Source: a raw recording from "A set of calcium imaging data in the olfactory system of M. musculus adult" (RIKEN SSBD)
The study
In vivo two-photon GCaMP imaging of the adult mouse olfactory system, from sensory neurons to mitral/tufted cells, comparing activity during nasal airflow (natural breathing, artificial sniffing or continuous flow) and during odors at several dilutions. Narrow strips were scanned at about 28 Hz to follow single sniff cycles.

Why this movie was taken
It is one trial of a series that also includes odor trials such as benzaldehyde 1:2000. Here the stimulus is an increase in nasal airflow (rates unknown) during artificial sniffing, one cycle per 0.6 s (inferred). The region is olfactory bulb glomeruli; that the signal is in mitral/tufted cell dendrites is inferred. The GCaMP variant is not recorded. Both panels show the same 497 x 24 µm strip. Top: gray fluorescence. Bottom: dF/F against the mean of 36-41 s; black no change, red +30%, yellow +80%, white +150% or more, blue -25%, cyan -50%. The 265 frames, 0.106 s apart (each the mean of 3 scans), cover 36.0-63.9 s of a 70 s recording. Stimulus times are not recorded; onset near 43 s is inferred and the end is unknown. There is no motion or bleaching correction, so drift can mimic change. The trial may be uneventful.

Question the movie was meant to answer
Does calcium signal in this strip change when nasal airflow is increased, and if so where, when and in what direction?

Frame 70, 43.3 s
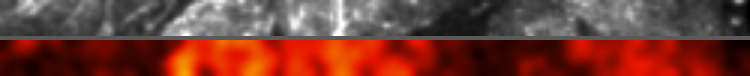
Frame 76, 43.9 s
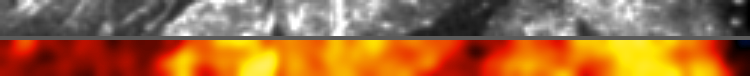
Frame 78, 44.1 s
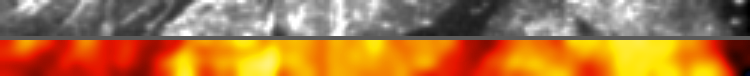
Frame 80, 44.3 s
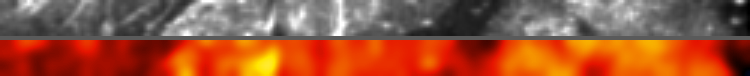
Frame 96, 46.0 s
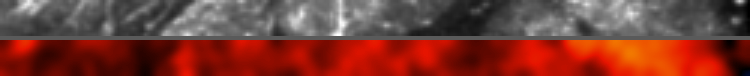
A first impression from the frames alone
The response holds for about three sniffs, then steps down within about one. The notes describe a decay that halved the response by 46 s. The kymograph beside the seam instead shows three near-equal pulses from 43.3 to about 44.9 s, a sharp fall near 45 s, a second shelf to about 47.2 s, then a low pulsing tail. The map at 44.7 s is still about as strong as at 44.1 s, yet by 45.5 s every territory is far lower. Simple exponential adaptation would cut the second and third pulses most. A plateau then a shared step suggests delayed gain control, for example presynaptic inhibition of receptor axons, loss of dendritic spiking or NMDA-driven calcium, or threshold-like receptor adaptation. The stimulus could also be stepped: a valve transient, or a short puff of trapped odour carried by the flow change. GCaMP build-up could hide some early adaptation.

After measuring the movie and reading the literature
Airflow response fades mostly smoothly, no shared step
In one recording from one strip of mouse olfactory bulb, more nasal airflow gave up to three similar sniff-locked pulses and then a fade that was better described as smooth than as stepped in 25 of 28 small areas, although whether the fade starts at once or about one sniff late cannot be decided.

The decisive tests cannot be run: there is no airflow replicate, flow or odor record, known indicator or original 28 Hz data. What follows rests on one trial in one strip.

When airflow rises, calcium climbs at 43.2-43.5 s and rides on a rhythm of about 0.60 s. The first reader saw three equal pulses, then a step shared by all territories. Near-equal pulses occur in 15 of 28 tiles, a sharp fall from sniff 3 to 4 in 3 of 28, and the whole plateau, fall and shelf in none. The full pattern appears in the larger patch beside the seam (1.14, 1.15, 1.07, 0.61, 0.50, 0.54, 0.48, 0.28), through which the displayed kymograph runs. The upright-fibre area slopes gradually (0.86, 0.89, 0.70, 0.63, 0.49) and the core is intermediate.

A smooth decline fits 25 of 28 tiles best: 19 with a delayed start and 6 without. Two steps win in 2 tiles, and a drop followed by exponential decay in 1. Delayed exponential beats two steps in five of five regions at free or fixed indicator decay. Injected steps were recognised, weakly at worst in the seam patch.

The reader argued that simple adaptation would cut the second and third pulses most. Calcium accumulation weakens that argument: with a fitted decay of 0.3-0.5 s, immediate exponential adaptation gives similar first and second crests. But evidence also runs against immediate adaptation. A delay of 0.5-1.1 s improves all five regional fits, and with a 0.15 s decay the preference is strong everywhere, while at 0.5 s it disappears. Delay and indicator decay therefore cannot be separated. The seam drop also exceeds additive sniff noise in 400 of 400 simulations, though not multiplicative noise, so a local step remains possible.

Three-scan averaging and sampling produce adjacent-crest ratios of only 0.93-1.08, and gray and colour panels agree, so processing did not create the seam drop. Blur could soften boundaries between patches. Axial motion is unmeasured.

In the benzaldehyde trial, most tiles decline gradually after near-equal second and third sniffs, though some right-hand tiles dip at the fourth. Raised signal lasts until about 55 s in the airflow trial; a flow overshoot remains possible.

The nearest opened paper describes sniff-by-sniff adaptation to odor, differing among glomeruli; feedback inhibition is a proposed contributor. Only the airflow stimulus differs, and the unread probable source may plot it. The finding is largely ordinary adaptation. Its cause and site are untested; no shared step supports delayed gain control.

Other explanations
1. Decline that truly starts 0.5-1.1 s late (within the smooth class). For: counts above. Against: vanishes if calcium decay is 0.5 s; slow or nonlinear indicator gives the same rounding. About 40%.
2. Shared delayed step (presynaptic inhibition, loss of dendritic spiking, threshold adaptation). For: 3-4 is the commonest largest drop (13 of 28). Against: sharp fall in 3 of 28; two-step best in 2 of 28. About 5%. The mechanisms are untested.
3. Real step confined to the seam patch, or sniff-to-sniff fluctuation there. Three adjacent tiles agree, but one event in one trial; fluctuation is somewhat likelier than mechanism.
4. Flow transient or odor puff. No flow or odor record. Signal stays above baseline to about 55 s, so 45 s is not stimulus end, but flow could overshoot and settle. Unequal glomerular sensitivity means unequal tiles do not exclude it. About 25% as a contribution.
5. Display scaling, clipping, sampling or in-plane motion as main cause: unlikely. Axial movement not excluded.

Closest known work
Nearest: PMC8059884 (opened, passages): glutamate input to mitral/tufted cells adapts, facilitates or is suppressed over successive inhalations of odor, differing between glomeruli, and correlates with their calcium. Same: sniff-by-sniff adaptation. Differs: odor, not airflow. Left as new: only that an airflow-evoked signal also fades over sniffs in this one trial, which the unread source may show.
PMC8578712 (opened, passages): blocking postsynaptic activity reduces adaptation across odor inhalations, consistent with feedback presynaptic inhibition. Candidate mechanism only.
PMC3027679 (opened, passages): deodorized airflow entrains rat mitral/tufted cells; no sniff-by-sniff calcium adaptation in passages read.
PMC13116878 (opened, passages): cites earlier work with airflow responses in about half of glomeruli, varying in size.
PMC7378796 (opened, passages): sniff-locking; cites about 150 ms GCaMP6f decay in visual cortex.
PMC5719977 (not opened; search abstract): mitral cells adapt to continuous odor.

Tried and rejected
Single hard step: worse than immediate exponential in 5 of 5 regions, AIC by about 45-92. Logistic: from 5 worse to 5 better. Plateau, drop, then exponential: not cleanly rejected; with free decay it beat immediate exponential by 2-17 in four regions and tied in one, and was about equal to delayed exponential, but was best in only 1 of 28 tiles (shorter optimisation). Drive estimates with decay 0.2 or 0.5 s fall by sniff 3 in 5 of 5 regions; at 1.0 s they are over-corrected. Repeated frames, drift, clipping, colour coding, sampling. Could not run: original 28 Hz frames, flow or odor logs, airflow replicates, pharmacology, receptor-terminal imaging.

